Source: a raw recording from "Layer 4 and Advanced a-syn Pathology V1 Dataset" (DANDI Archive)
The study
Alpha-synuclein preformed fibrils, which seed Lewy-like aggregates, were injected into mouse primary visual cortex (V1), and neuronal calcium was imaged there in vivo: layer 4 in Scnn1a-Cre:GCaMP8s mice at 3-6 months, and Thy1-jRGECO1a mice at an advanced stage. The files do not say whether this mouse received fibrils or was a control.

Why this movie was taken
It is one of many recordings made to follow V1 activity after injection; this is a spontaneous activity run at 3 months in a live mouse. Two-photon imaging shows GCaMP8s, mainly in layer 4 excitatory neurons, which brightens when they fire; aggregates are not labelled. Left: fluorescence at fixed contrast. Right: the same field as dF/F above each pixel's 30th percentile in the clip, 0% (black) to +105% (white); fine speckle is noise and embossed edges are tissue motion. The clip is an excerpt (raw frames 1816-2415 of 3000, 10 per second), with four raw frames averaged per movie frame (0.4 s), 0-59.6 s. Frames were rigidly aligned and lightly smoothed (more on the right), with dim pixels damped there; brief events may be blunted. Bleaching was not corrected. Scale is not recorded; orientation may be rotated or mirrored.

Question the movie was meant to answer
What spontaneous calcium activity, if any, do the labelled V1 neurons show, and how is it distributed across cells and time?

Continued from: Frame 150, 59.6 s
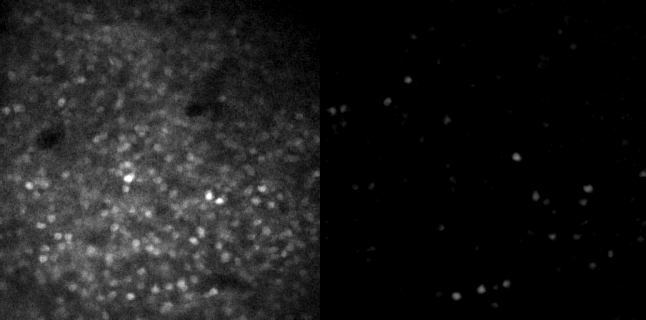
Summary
Layer 4 excitatory neurons in visual cortex receive thalamic input and excite one another, while local inhibition keeps firing sparse; spiking admits calcium, which brightens GCaMP8s. For the first 27 s the field was steady, and a small minority of visible somata rose above baseline on their own schedules. A lower-left neuron stayed mostly high, probably firing repeatedly, while its neighbours slowed or flared; a lower-right cell jumped at 15.2 s and cells beside a probable vessel and in the upper tissue came and went. At 27.6 s the tissue shifted. A neuron above the bright central cell lit up in that step, the lower-left neuron faded by 29.6 s, and a local trio emerged at 31.6–32.8 s, all in moving or displaced tissue. The apparent lull to 35.6 s was largely a 15% field-wide dimming that also affected vessel gaps. By 39.6 s other neurons stood out. One right-of-centre neuron dominated from 40.8 to about 51 s, then waned with a partial rebound. A row of neurons near the bottom rose together at 58.4–58.8 s.

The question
The movie answers partly. Spontaneous activity is present: it is sparse, scattered and unevenly shared, with a few neurons elevated for seconds and others brief, and no frame shows a network-wide burst or travelling wave. The clearest evidence lies within the steady stretches, such as the rises at 6.4, 15.2 and 21.6 s and the waning at 51–60 s. Whether the active set truly changed at mid-clip is unresolved. Quiet somata varied by about 3% within the first 27 s but by about 8% across the movement, and some 30–50 somata each way differed by over 15%. In other awake mouse cortex, axial shifts of a few micrometres make some labelled structures brighter and others dimmer (PMC7318612), though somata less than synapses. Because the baseline comes from the whole clip, a cell in focus for only half of it can look continuously active there. The fluctuating haze mostly followed overall brightness, so it does not report dendritic or axonal input. Spike rates, true synchrony and the silent fraction remain unknown. Nothing can be attributed to alpha-synuclein.

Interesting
1. Single neurons stayed elevated for about 10 s or longer while neighbours changed. This could mean sustained depolarisation with repeated firing, slow calcium clearance, or a baseline set while the cell was out of focus. I am confident of the brightness, moderately of firing where it rose or fell in a steady field. Targeted electrical recording during imaging, with a stable anatomical marker to track depth, would separate them.

2. Nearby cells were sometimes up together. The bottom row at 58.4–58.8 s is the better case, because somata rose and almost none fell; the trio at 31.6–32.8 s coincided with movement. They could share thalamic or recurrent input. Confidence is low with so few events; correlations across the full 3000 frames against shuffled data, with depth and brightness correction, would test this.

3. The bright central neuron kept high fluorescence but gave little dF/F beyond displacement crescents, and a compact signal on its upper-right side at about 44–51 s may come from a second, overlapping soma. The bright cell could overexpress the sensor, carry high resting calcium or fire persistently. The brightness is certain, the cause unknown. A depth stack, repeated imaging and later histology for nuclear GCaMP8s could distinguish these.

